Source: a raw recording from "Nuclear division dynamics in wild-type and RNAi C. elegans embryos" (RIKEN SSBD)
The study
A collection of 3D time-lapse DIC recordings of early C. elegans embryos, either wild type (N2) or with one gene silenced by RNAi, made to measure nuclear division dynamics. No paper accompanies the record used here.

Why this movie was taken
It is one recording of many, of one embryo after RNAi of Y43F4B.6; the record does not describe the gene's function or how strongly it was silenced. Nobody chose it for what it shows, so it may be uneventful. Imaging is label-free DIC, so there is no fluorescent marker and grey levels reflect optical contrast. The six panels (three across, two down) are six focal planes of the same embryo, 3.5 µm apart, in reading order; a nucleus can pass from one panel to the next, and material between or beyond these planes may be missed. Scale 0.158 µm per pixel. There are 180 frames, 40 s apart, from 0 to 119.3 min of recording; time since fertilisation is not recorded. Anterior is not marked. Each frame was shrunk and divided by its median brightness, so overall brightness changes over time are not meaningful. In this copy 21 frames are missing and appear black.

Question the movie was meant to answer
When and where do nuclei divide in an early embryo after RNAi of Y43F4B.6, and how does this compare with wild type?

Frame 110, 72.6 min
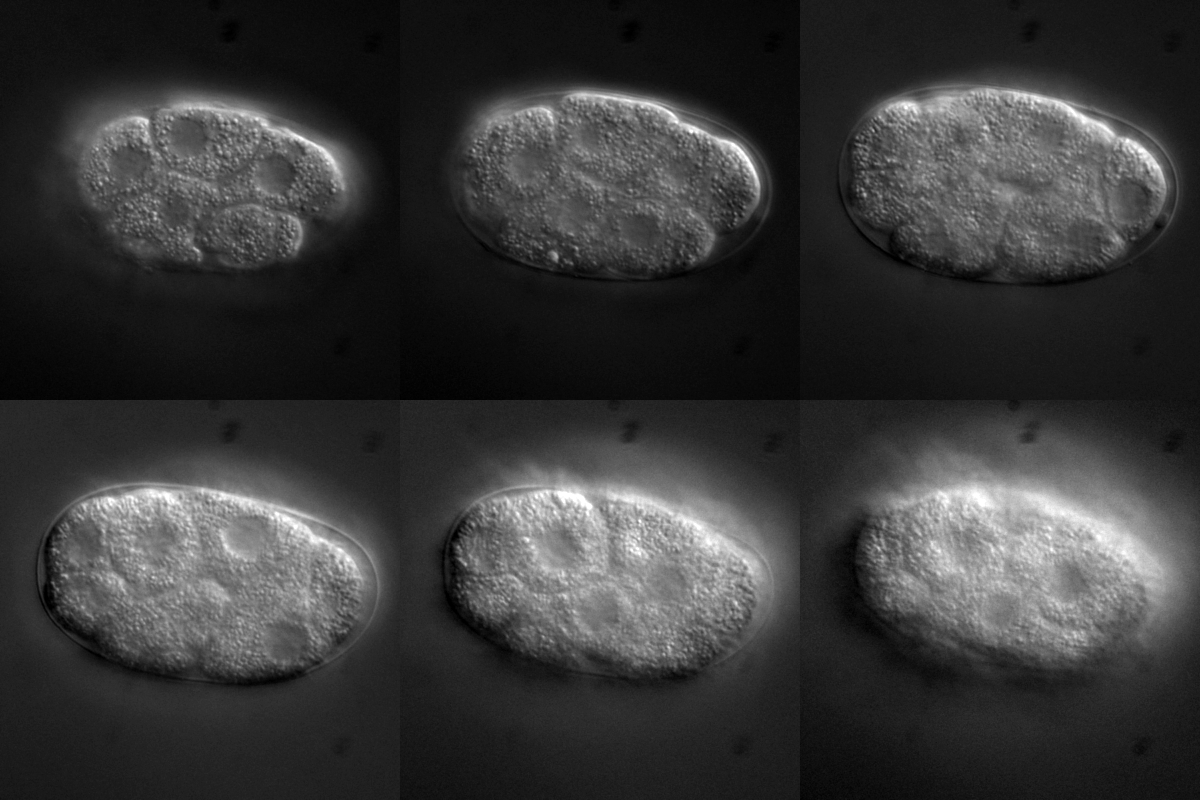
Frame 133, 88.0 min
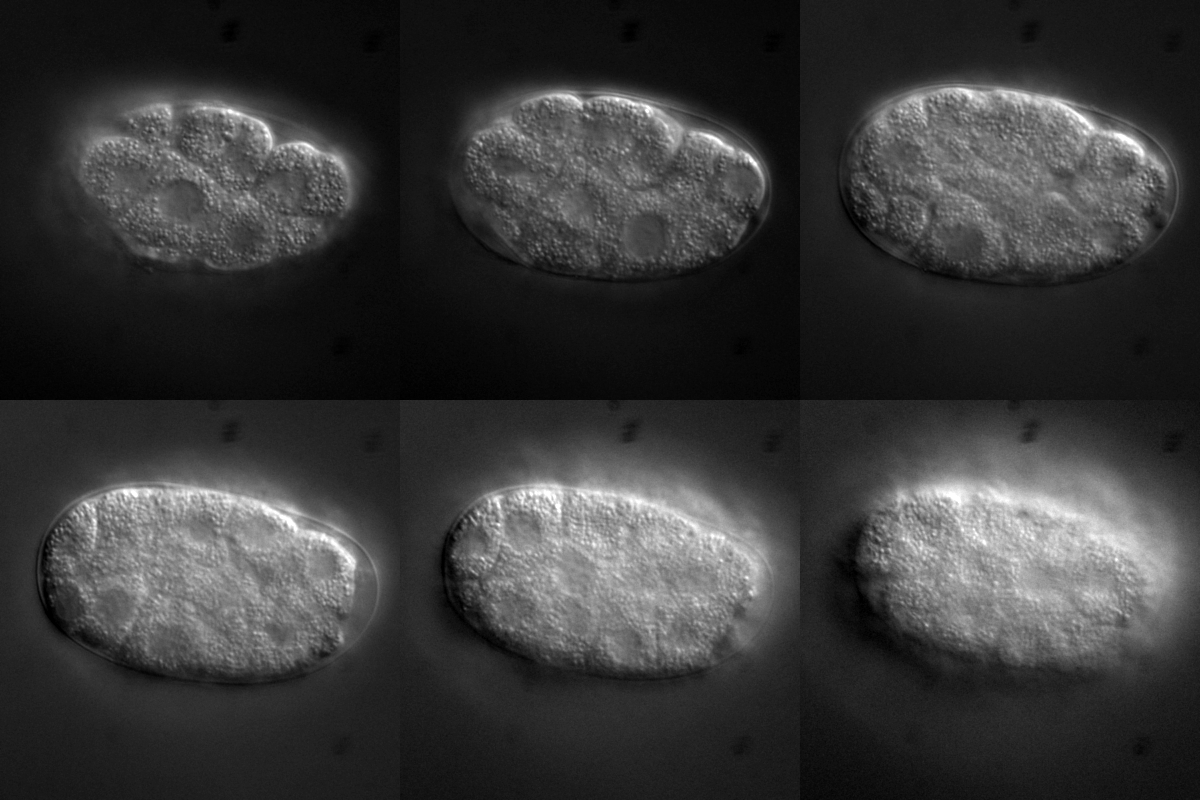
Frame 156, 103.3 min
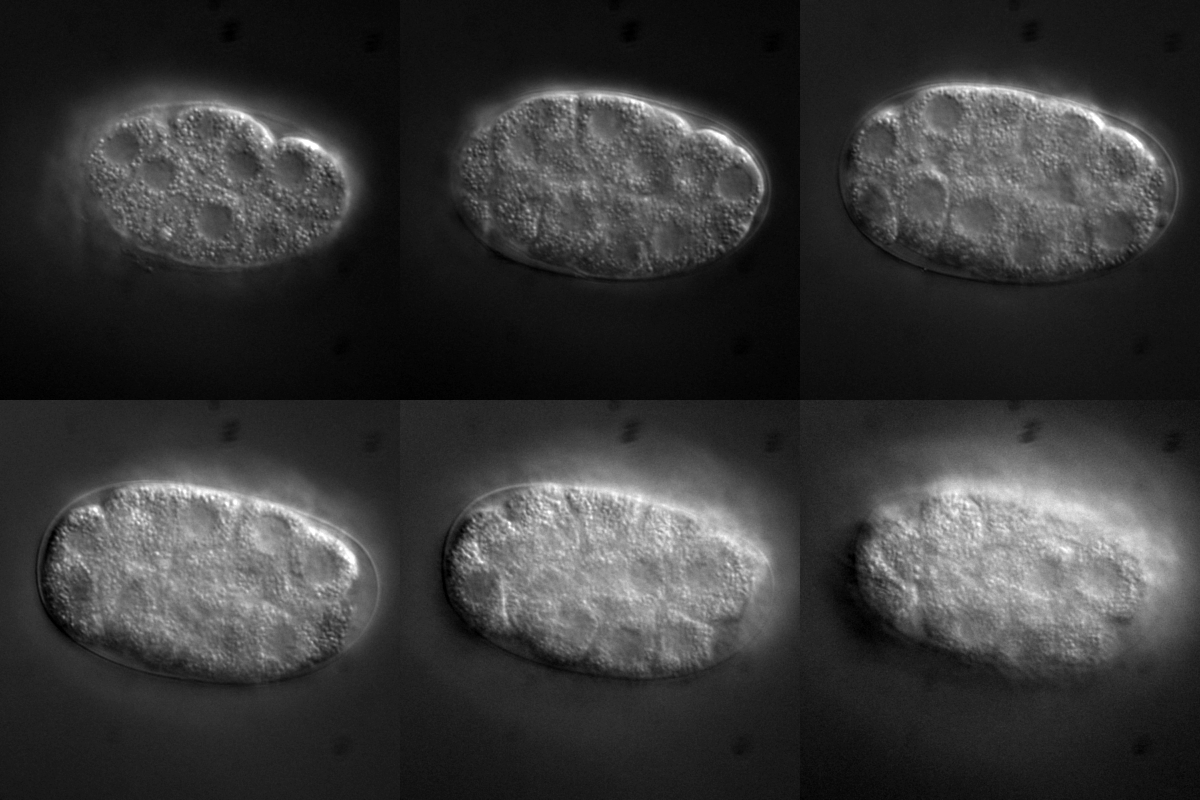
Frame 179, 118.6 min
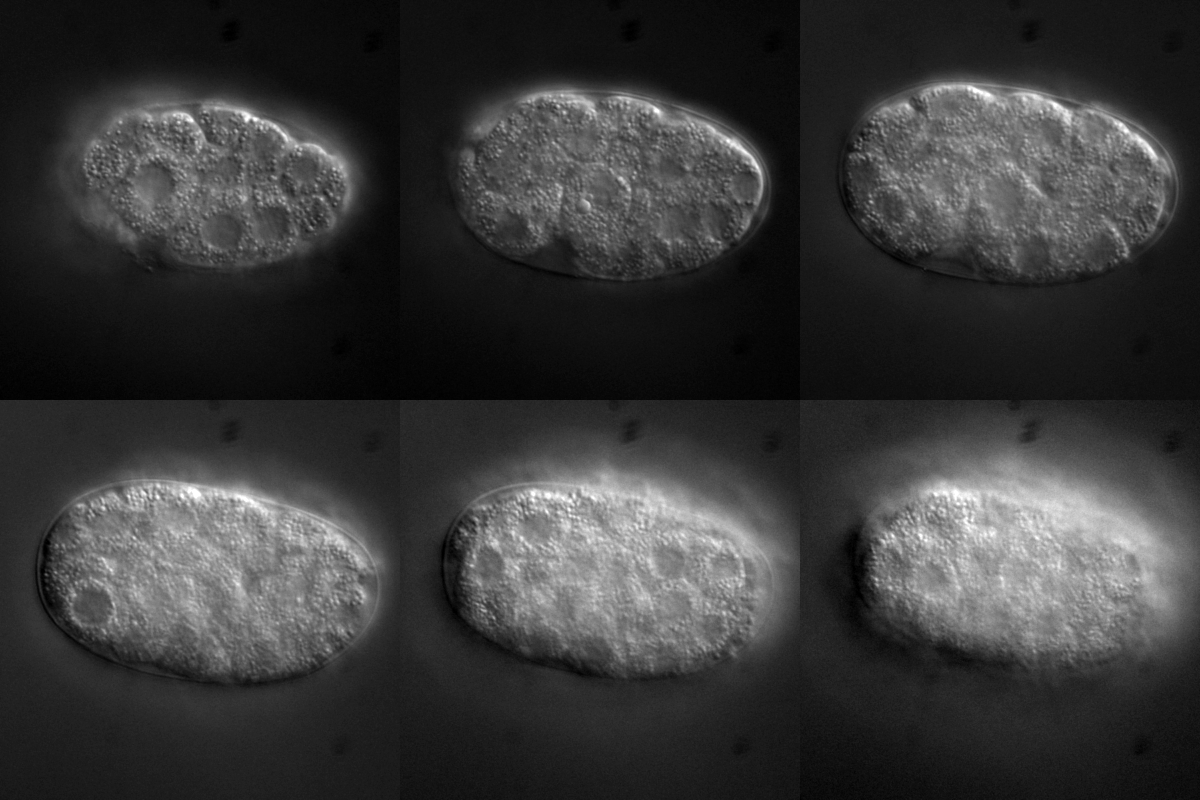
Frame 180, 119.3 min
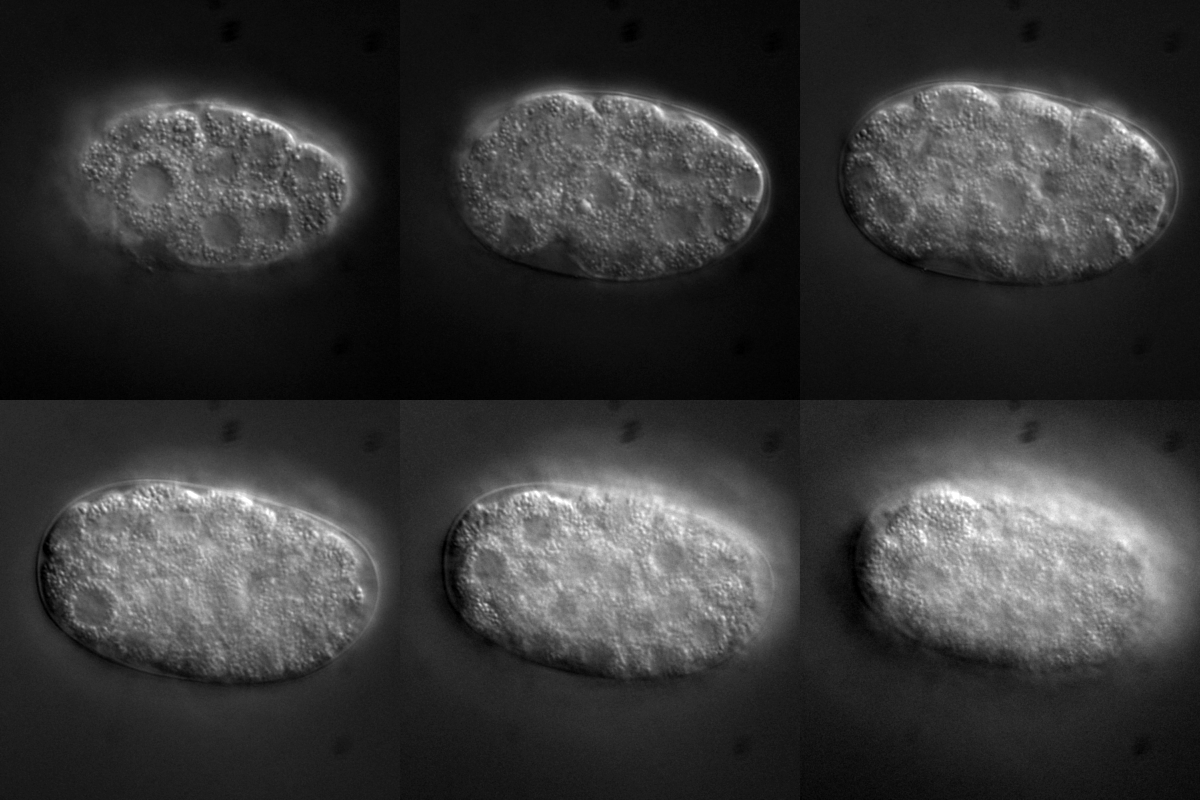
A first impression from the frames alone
Gut-precursor nuclei lose definition before closure is visible, with Ep apparently leading Ea. Seen: E-cell nuclei are large at 115.3 min; by the notes Ep shrinks and blurs from 116.7 while Ea softens by 118.6, and the ventral cleft persists. Known: wild-type E daughters are covered before division. Inference: mitotic entry may be outrunning internalisation, with a small Ep-first offset. Nuclear breakdown and division are not shown, and a depth shift remains plausible.

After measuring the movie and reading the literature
Rear gut precursor loses its nucleus on schedule
In this one RNAi-treated worm embryo, one of the two gut-precursor cells (the rear one) loses its visible nucleus in the last minutes of the recording, probably because it is starting to divide, at about the same interval after its mother's division as in the one normal embryo that could be measured.

What is missing comes first. The recording ends before any division products appear, ventral cover cannot be resolved with planes 3.5 µm apart, and cell names in this movie rest on tracking by eye.

The smaller two-cell-stage blastomere is on the left and EMS at the bottom, so anterior is right and ventral down. E divides at about frames 105-107; its daughters were followed to the end, Ep left and Ea right.

The observation holds for one of the two cells. Ep has a crisp nuclear rim at frames 170-172, fades at 173 and is gone by 178. Its smoothness falls from -3.6 to about -1.8, with reversals at 175 and 179. Plane 2 stays granular, planes 4-5 do not gain, and a neighbouring nucleus is unchanged. Plane 1 becomes smoother meanwhile, but that nucleus was already there while Ep was visible in planes 3-4. Ea is still an evident nucleus at frame 180, only softer in plane 2.

Scheduled mitotic entry of Ep is the likeliest cause (about 80%). From E division to Ep loss takes about 47-49 min; in the one scored wild type, the two daughters lose their nuclei after about 70-75 frames, the same within error. Published wild-type E daughters cycle in about 40-42 min and divide at the 28-cell stage, just after ingression begins. The interval here is longer, not shorter, so mitosis outrunning internalisation is not supported. A lingering ventral notch is also seen in the wild type 3-5 min before its Ea nucleus is lost.

The control has limits. In the wild type, no daughters were found near Ea after its nucleus was lost, and the smooth bodies near Ep may include a neighbour's nucleus. It shows that the measure detects loss of a nucleus, not that division followed. Frames 155-165 there could not be viewed.

Ep goes before Ea here; in the scored wild type Ea goes first by two frames. That is one embryo each, near the scoring error. A second wild-type pair was dropped because it failed the lineage check; had it been right, its posterior cell went first, which would speak against an RNAi effect. The second RNAi embryo ends too early, and two wild types were not scored.

No projection or averaging was used; the early end of the film, black frames and plane spacing are the real limits. The record has no paper. PMC4152275 is the nearest work opened and already describes this timing. Nothing new is established; the Ep-first order is a lead for a histone-marked repeat in more embryos.

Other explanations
1) Intact nucleus moved in depth or out of focus. For: 3.5 µm spacing, cells moving inward, plane 1 smoother as Ep fades. Against: granular plane 2 between, planes 4-5 do not gain, plane-1 nucleus present beforehand, neighbour unchanged. About 12% for Ep; about 40% for the slight softening of Ea.
2) Premature E division from lost E fate or failed gastrulation. For: a notch persists. Against: 47-49 min interval is like the wild type here and not shorter than the published 42 min; both nuclei had moved inward (Ea from y about 240 at f130 to about 200 at f172). Under 5%.
3) Wrong cell names. For: by-eye tracking across black frames, no automatic check in the main movie. Against: both cells trace to the E division and lie in the expected order. About 8%.
4) RNAi reverses Ea/Ep order. For: Ep lost by f178 while Ea is intact at f180 here; Ea first in 1 of 1 scored wild type. Against: one embryo of each, 2-3 frame offsets close to the scoring error, Ep signal not monotonic, and the dropped wild-type pair, if correctly named, would also be posterior first. About 5%.

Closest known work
Nearest, PMC4152275 (opened, passages): wild-type Ea/Ep cycle of about 40-42 min, 2E division at the 28-cell stage about 19 min after 2MS, ingression from the 26-cell stage; wee-1.1 mutants divide E daughters at 32 min without harm to gastrulation; embryos failing to make gut divide them early and do not start gastrulation. Same: E daughters enter mitosis soon after ingression starts. Differs: other genotypes, division scored directly, and a cycle 5-7 min shorter than the interval here (possibly temperature; untested). The 2MS interval was not measured here. Left as new: nothing established; only the unreplicated Ep-first order, whose published wild-type order I did not find in the passages read.
PMC3583717 (opened, passages): Ea/Ep internalise at the 26-cell stage and are sealed by a rosette; not this gene.
PMC4501849 (opened, opening passages only): RNAi screen of sister-division asynchrony; whether it covers Ea/Ep or this gene was not determined.
Abstracts only: PMC10016700 (later ventral cleft closure); PMC10634869 and PMC5222697 (klp-19, the name I recalled for this gene and did not verify).

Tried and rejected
Shading-gradient template: high in nearly every plane, did not separate nuclei from cytoplasm. Tracking script without output. Backward tracking: the pair in wt_N2_030221_01 stayed apart to f85 with no common mother, so dropped; its posterior member was lost at f141-142 and the anterior at about f143-145. The tracker did not merge the wt_N2_030218_05 pair either: at f85 they are 37 px apart, with no clear nucleus at the Ep position (-1.9), so their common origin rests on the pictures. Character maps of granularity could not separate fluid from nucleus, so no claim about cover. Wild-type f155-165 could not be viewed. Could processing have made it? There is no projection or averaging: six separate planes. Contrast enhancement was used only for viewing; smoothness was measured on decoded frames. Shrinking, compression and median scaling act on the whole frame and would not remove one nucleus while its neighbour stays. The excerpt does matter: the film ends before division, black frames hide some steps, and 3.5 µm gaps could hide displaced material.

